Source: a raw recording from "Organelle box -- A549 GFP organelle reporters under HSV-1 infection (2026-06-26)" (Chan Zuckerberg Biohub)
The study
Live human lung adenocarcinoma cells (A549), each well carrying one GFP-tagged organelle marker, were left uninfected or infected with mCherry-tagged herpes simplex virus 1 at MOI 3 and imaged on a spinning-disk confocal.

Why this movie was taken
It is one of 9 uninfected fields with this marker, a comparison for 32 infected fields (wells B3, C3). Fields of one well may overlap and are not independent replicates. Top left: GFP-tagged SLC3A2, a plasma membrane marker, as a maximum projection that may not span the cells' whole depth. Top right: label-free phase reconstructed from brightfield, one plane. Bottom left: the virus's mCherry channel, one plane; no virus was added here. Bottom right: Hoechst (DNA), one plane, so nuclei at other depths may be blurred or missed. Seven frames, at 0, 3, 6, 9, 12, 15 and 18 h after virus was added to the infected wells; cells can move, divide or detach unseen between frames. 0.352 µm per pixel. Fluorescence is reduced in size and shown at fixed contrast with gamma 0.7; the brightest parts can saturate. Bleaching, drift and focus are uncorrected. The field was not chosen for what it shows.

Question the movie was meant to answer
Without virus, what do the SLC3A2 signal, cell shape, cell number and nuclei look like over 18 h, and does anything change?

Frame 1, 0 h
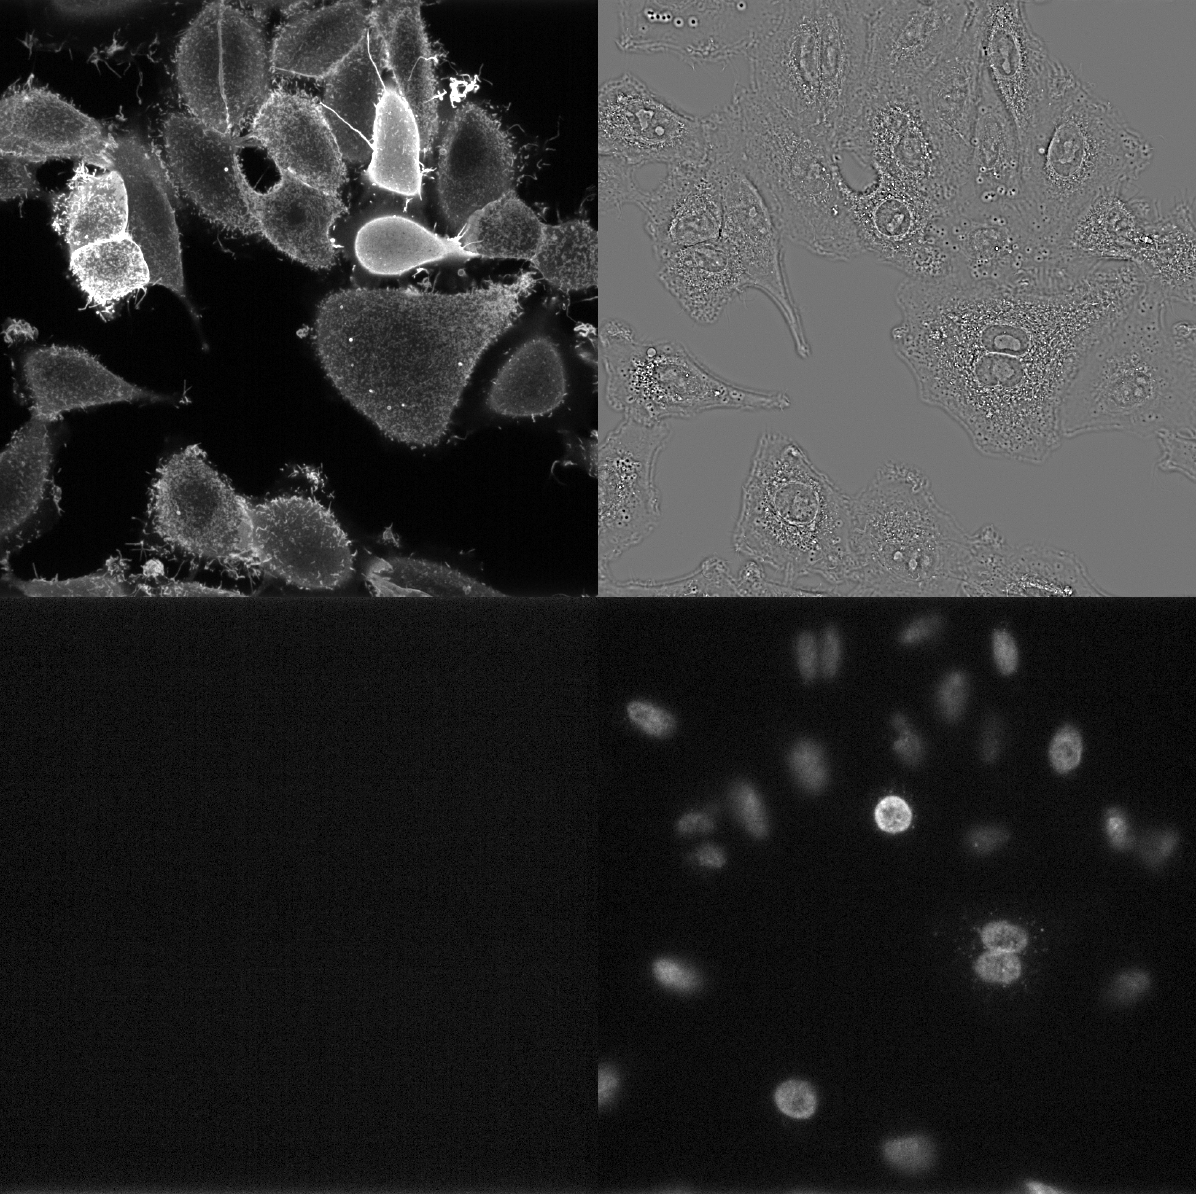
These A549 cells are adherent lung adenocarcinoma cells that spread, crawl and divide on their substrate. SLC3A2 (CD98 heavy chain) is a single-pass membrane glycoprotein. In other work it carries amino acid transporters such as LAT1 and xCT to the cell surface and binds β1 integrins, linking nutrient uptake to adhesion and growth (PMC10562705). In infected wells, HSV-1 could alter this membrane, round the cells and remodel their nuclei. This uninfected well shows how much changes without virus.

At 0 h the cells are well spread, clustered and subconfluent. Phase shows about a quarter of the field as bare substrate; SLC3A2 is dark over more than that, because the projection probably misses thin lamellae at the cell edges. SLC3A2 outlines the cells' surfaces, including short projections that are probably microvilli and filopodia, and seams where neighbours touch. Tapering tails on several cells suggest migration, though one frame cannot show movement. Marker level varies widely: two abutting cells and two smoother cells, one teardrop-shaped and one trailing long threads, far outshine their neighbours, probably through unequal expression, although cell height also adds to a projection.

The largest cell holds two touching nuclei with no SLC3A2 seam between them, so it is probably binucleate, perhaps after failed cytokinesis. One round nucleus is especially Hoechst-bright, but phase still shows its outline and nucleoli, so it is probably in interphase and well focused. No clear mitotic figure is visible, and mCherry is at background, as expected.

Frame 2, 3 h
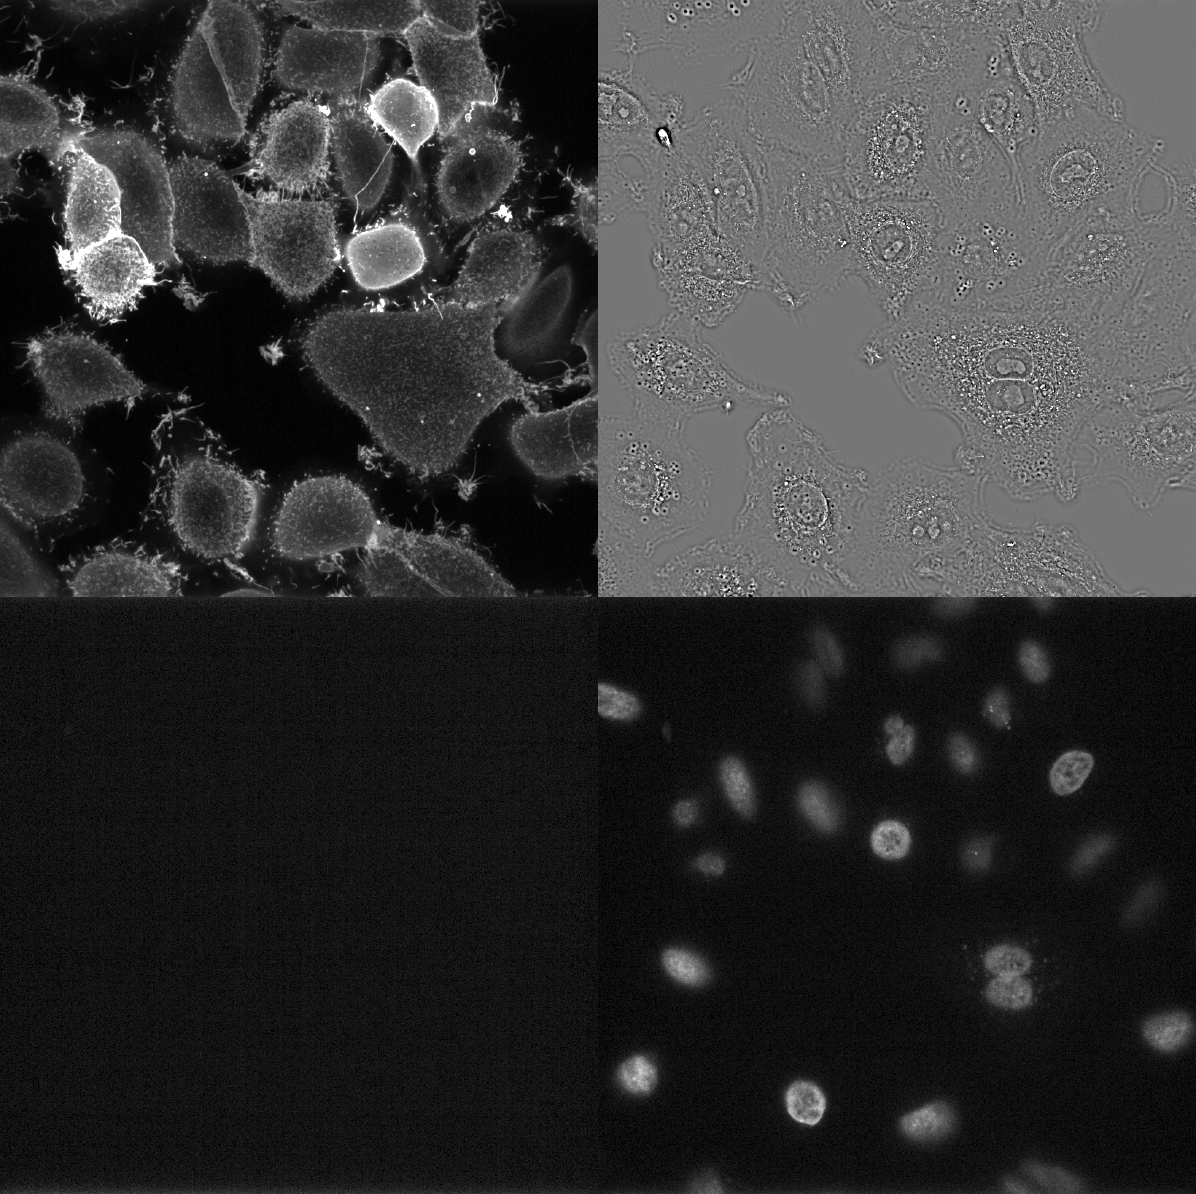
Without virus, the cells are crawling, spreading and reshaping. The long-tailed cell beside the bright pair has pulled its tail in as its nucleus shifted the same way, as expected of a trailing edge releasing its adhesions. The teardrop cell has also lost its tail and become compact. The other smooth, bright cell, elongated at 0 h, has shortened to a drop with a small tail; an SLC3A2-positive thread beside it, like the longer ones it already bore at 0 h, is probably a retraction fibre. Two cells beside the former small gap have drawn apart, with fine fibres between them; one of them has a bilobed nucleus. The bright cells stay bright, consistent with stable expression differences.

The large cell keeps its paired nuclei, supporting binucleation. The round, Hoechst-bright nucleus, in the other cell that drew apart, is still undivided and keeps its outline and nucleoli in phase, so it was not entering mitosis at 0 h and has not clearly done so now; G2 is possible. No mitotic figure is visible.

Lamellae seen in phase have cut the bare substrate from about a quarter of the field to roughly 15%. Several seemingly isolated SLC3A2 tufts sit on these thin edges and are probably ruffles.

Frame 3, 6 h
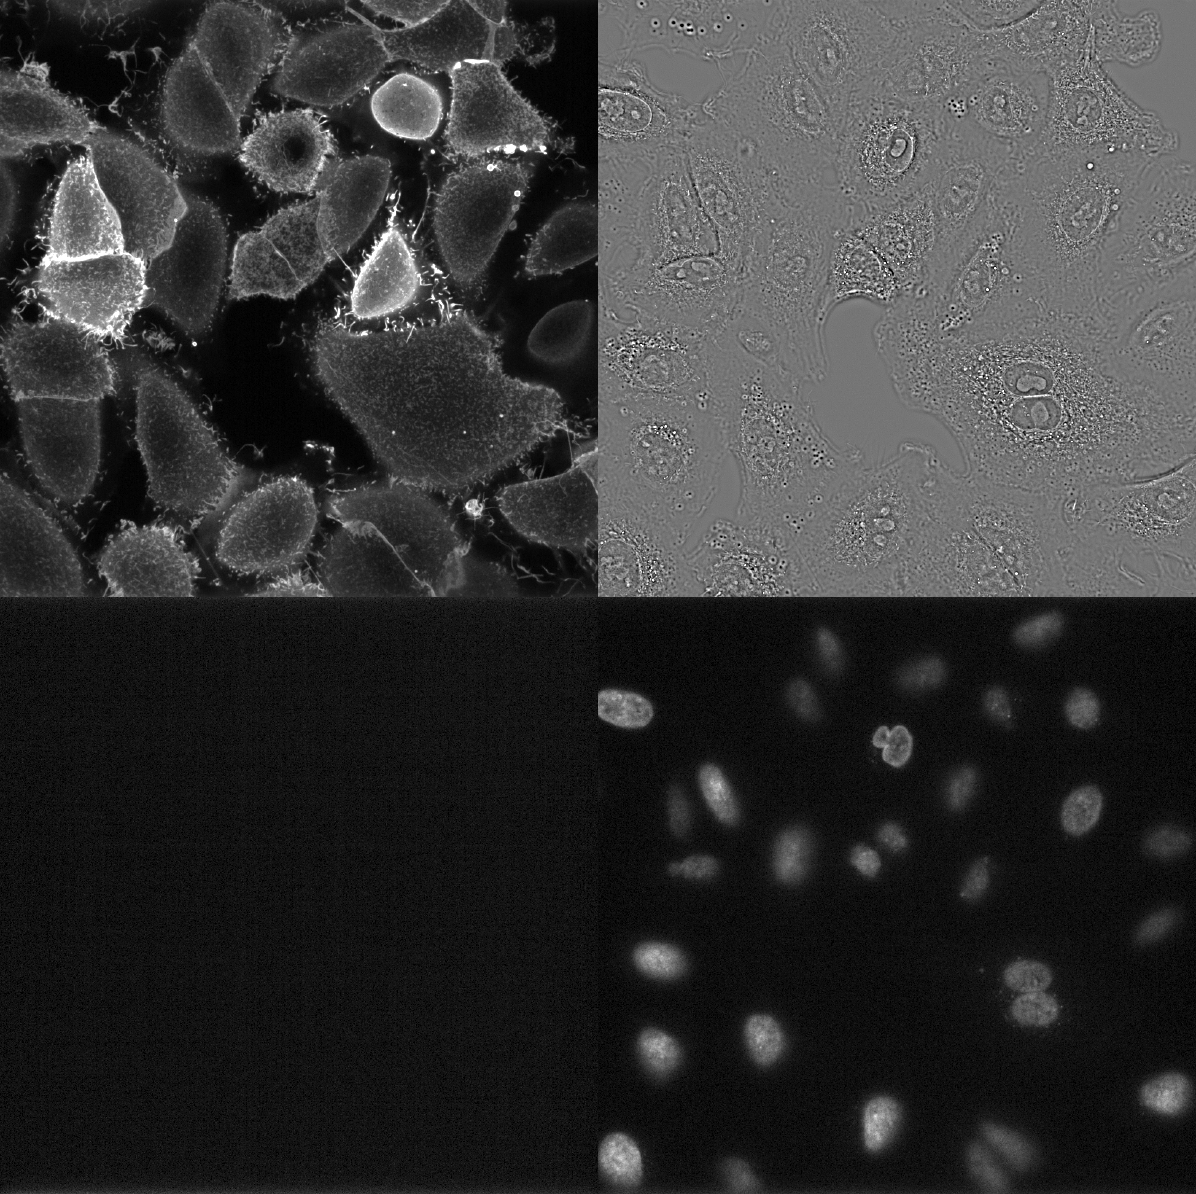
Without virus, at least one cell has probably completed mitosis. Where the cell with the round, Hoechst-bright nucleus sat, two small cells now adjoin along a fresh SLC3A2 seam. Each has a compact nucleus of about 100 µm², replacing one of about 180 µm². That nucleus still looked intact at 3 h, so late G2, rounding, segregation and cytokinesis would all fit unseen inside the 3 h gap.

The epithelial cells are also closing the open substrate. Cells around it have shifted inward, and phase shows their lamellae reducing it to a narrow crescent, with only about 5% of the field still bare. Two previously separate cells at its margin have met and formed a straight SLC3A2 seam. Their nuclei were already apart at 3 h, so this is contact, not division.

The two smooth bright cells have changed shape again: the upper one has lost its tail and rounded, while the former teardrop tapers once more and extends projections, so its tapering is reversible. In the bright pair, the round member has flattened against its partner. The cell with the bilobed nucleus is now thicker and rounder in outline, with its lobes in sharp focus. The large cell stays binucleate, and mCherry stays at background.

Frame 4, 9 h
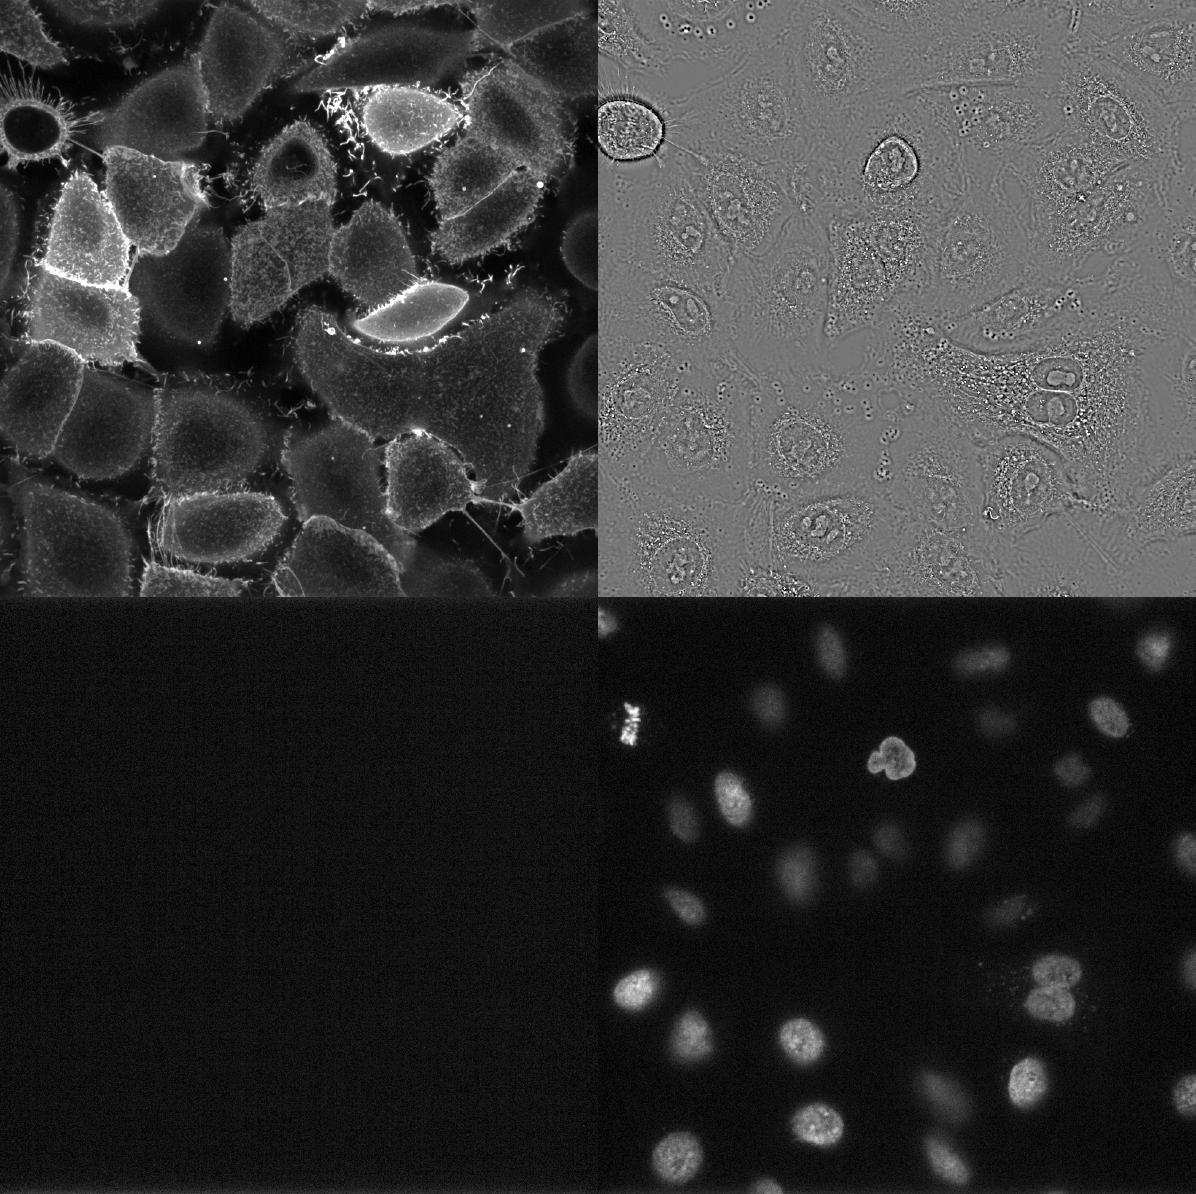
Uninfected cells are still cycling: a cell at the field's edge is now in mitosis. It was spread at 6 h with an intact nucleus. Now it is round, its DNA condensed into a bar consistent with a metaphase plate seen edge-on, and SLC3A2-positive retraction fibres still tether it. Its hollow SLC3A2 ring probably means the tall cell exceeds the projected depth, not that marker was lost.

A second division has probably finished unseen. The cell next to the upper bright cell is still single, but where one cell lay just below that neighbour, two now share a straight seam, with nuclei of about 120 µm² each in place of one of about 210 µm². The earlier daughter pair has enlarged, as expected of respreading.

Another cell has thickened around a nucleus that was bilobed and is now three-lobed. Without condensed chromosomes this is not clear mitosis; nuclear dysmorphia or early detachment is possible. So rounding and odd nuclei occur without virus.

Lamellae have closed the crescent of open substrate, and the binucleate cell has become concave around the tapered bright cell. mCherry stays at background.

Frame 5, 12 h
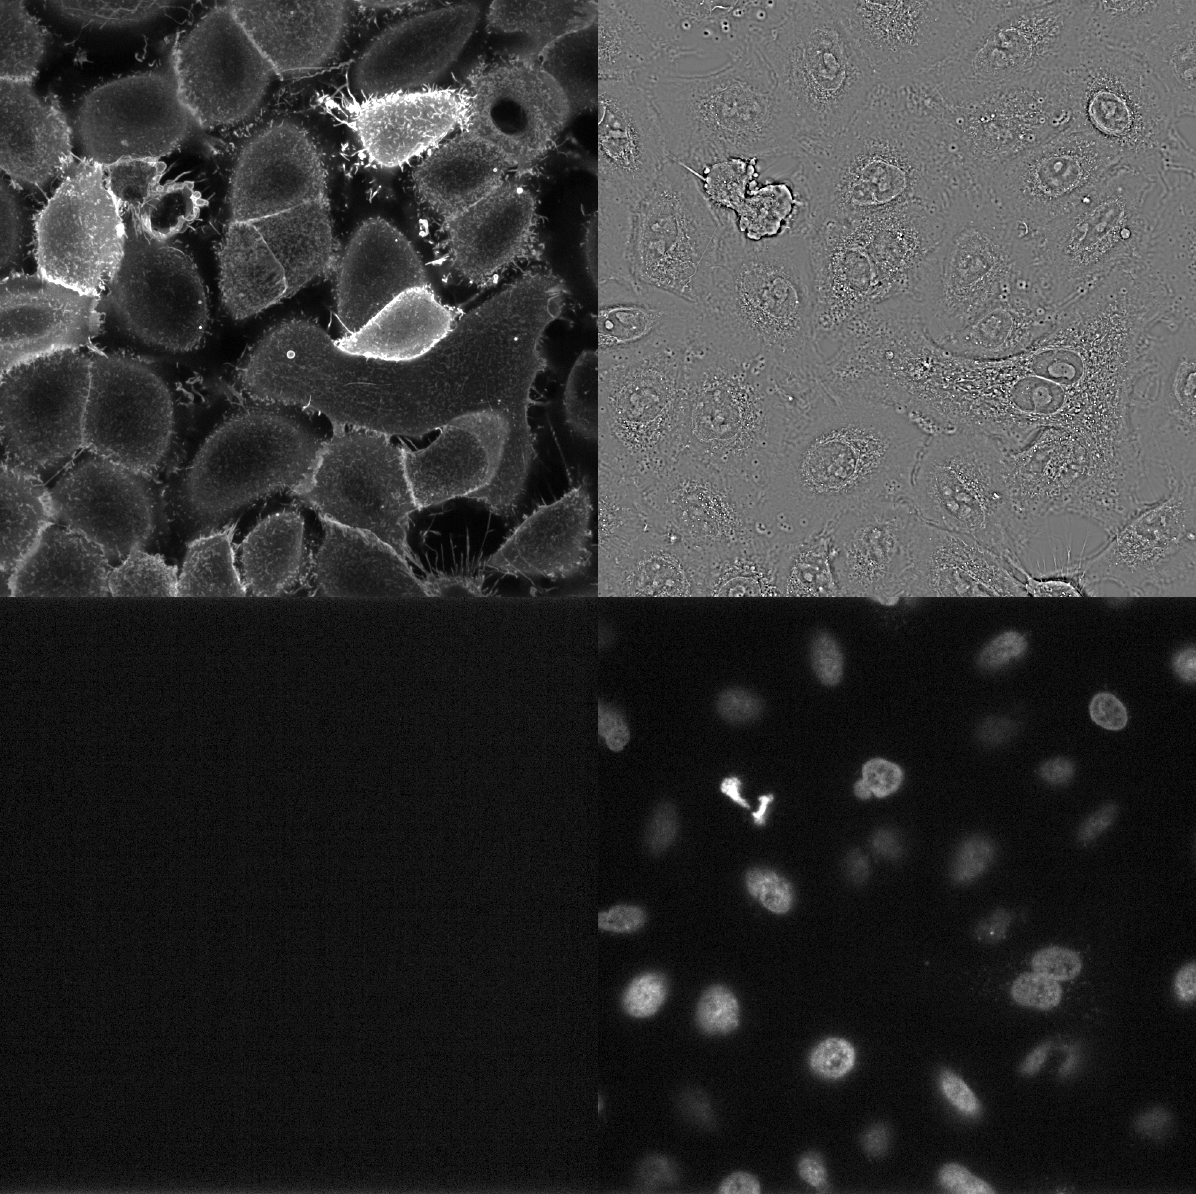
Without virus, a division is now caught in progress: the cell that was spread beside the bright pair at 9 h is in late anaphase or telophase. It has rounded and is pinching into two lobes around separate condensed DNA masses. Its blebbing SLC3A2-positive surface fits cortical contraction in cytokinesis. A tail on one mass could be lagging chromatin or a bridge, but one plane cannot settle it.

The edge metaphase cell is gone. A flatter cell with an interphase nucleus now sits nearby, probably a daughter after mitotic exit. Two more divisions have probably finished unseen near the lower edge. In one, two small cells share a new seam where one larger cell lay. In the other, a very large cell with a nucleus of about 250 µm² has given way to two adjoining cells with nuclei of about 160 µm², and a small phase-bright body between them could be a midbody remnant.

The cell with the lobed nucleus has respread, leaving one main lobe and a small bud, which argues against detachment. Beneath the binucleate cell, a neighbour has shifted against or over it, and its nuclear signal is now arched or paired; deformation or division is possible. Nearby, retraction fibres cross reopened space. mCherry stays at background.

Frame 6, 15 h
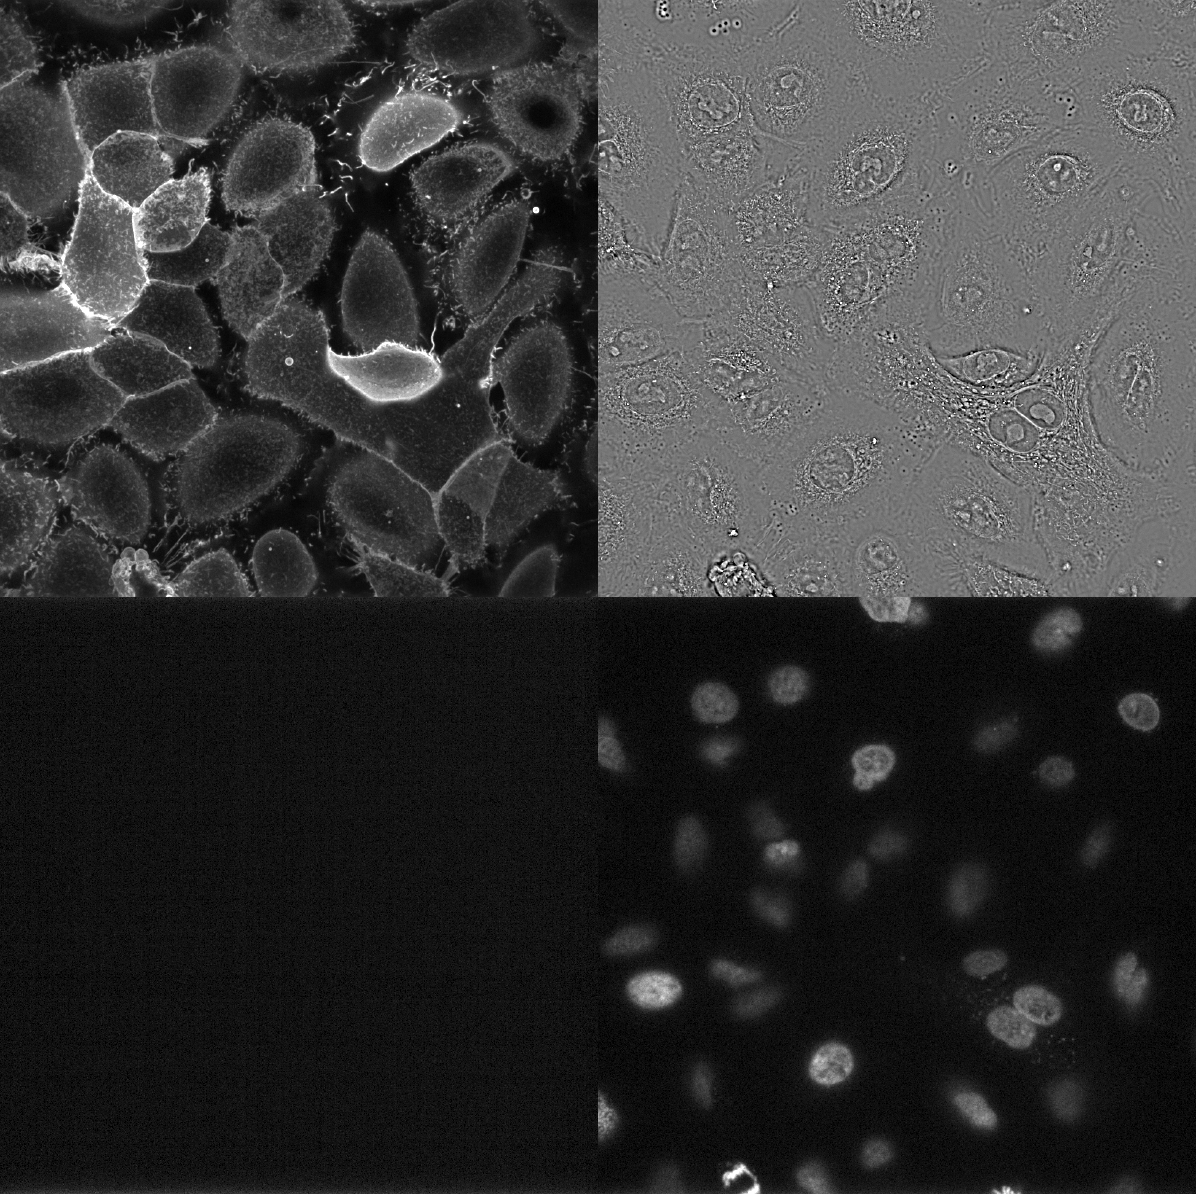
Without virus, cells keep dividing and the sheet grows more crowded. The dividing cell beside the bright pair has very probably completed cytokinesis, and its pale neighbour below has very probably divided too, unseen. The pale cell's large nucleus has become two smaller ones across a new seam, with a phase-bright body there that could be a midbody. Two SLC3A2-bright specks it carried at 12 h now appear one in each pale cell, and both cells keep its low marker level. The two more strongly labelled small cells above them are then probably the daughters of the cell seen dividing at 12 h. A third division is clear lower down, where one cell with a large nucleus has become two small, seamed cells with smaller, parallel nuclei.

At the lower edge another cell has rounded, with blebs, retraction fibres and very bright, ring-like DNA. This is probably mitosis, perhaps a chromosome ring, but apoptosis is possible because the field cuts it off.

The upper bright cell has lost its dense projections and become smooth, leaving SLC3A2-positive threads on the substrate, probably torn retraction fibres. The other has curved into a crescent against the still-binucleate cell, its nucleus flattened too.

Beneath it, the arched nucleus now looks single and rounded, favouring reversible deformation over division. mCherry stays at background.

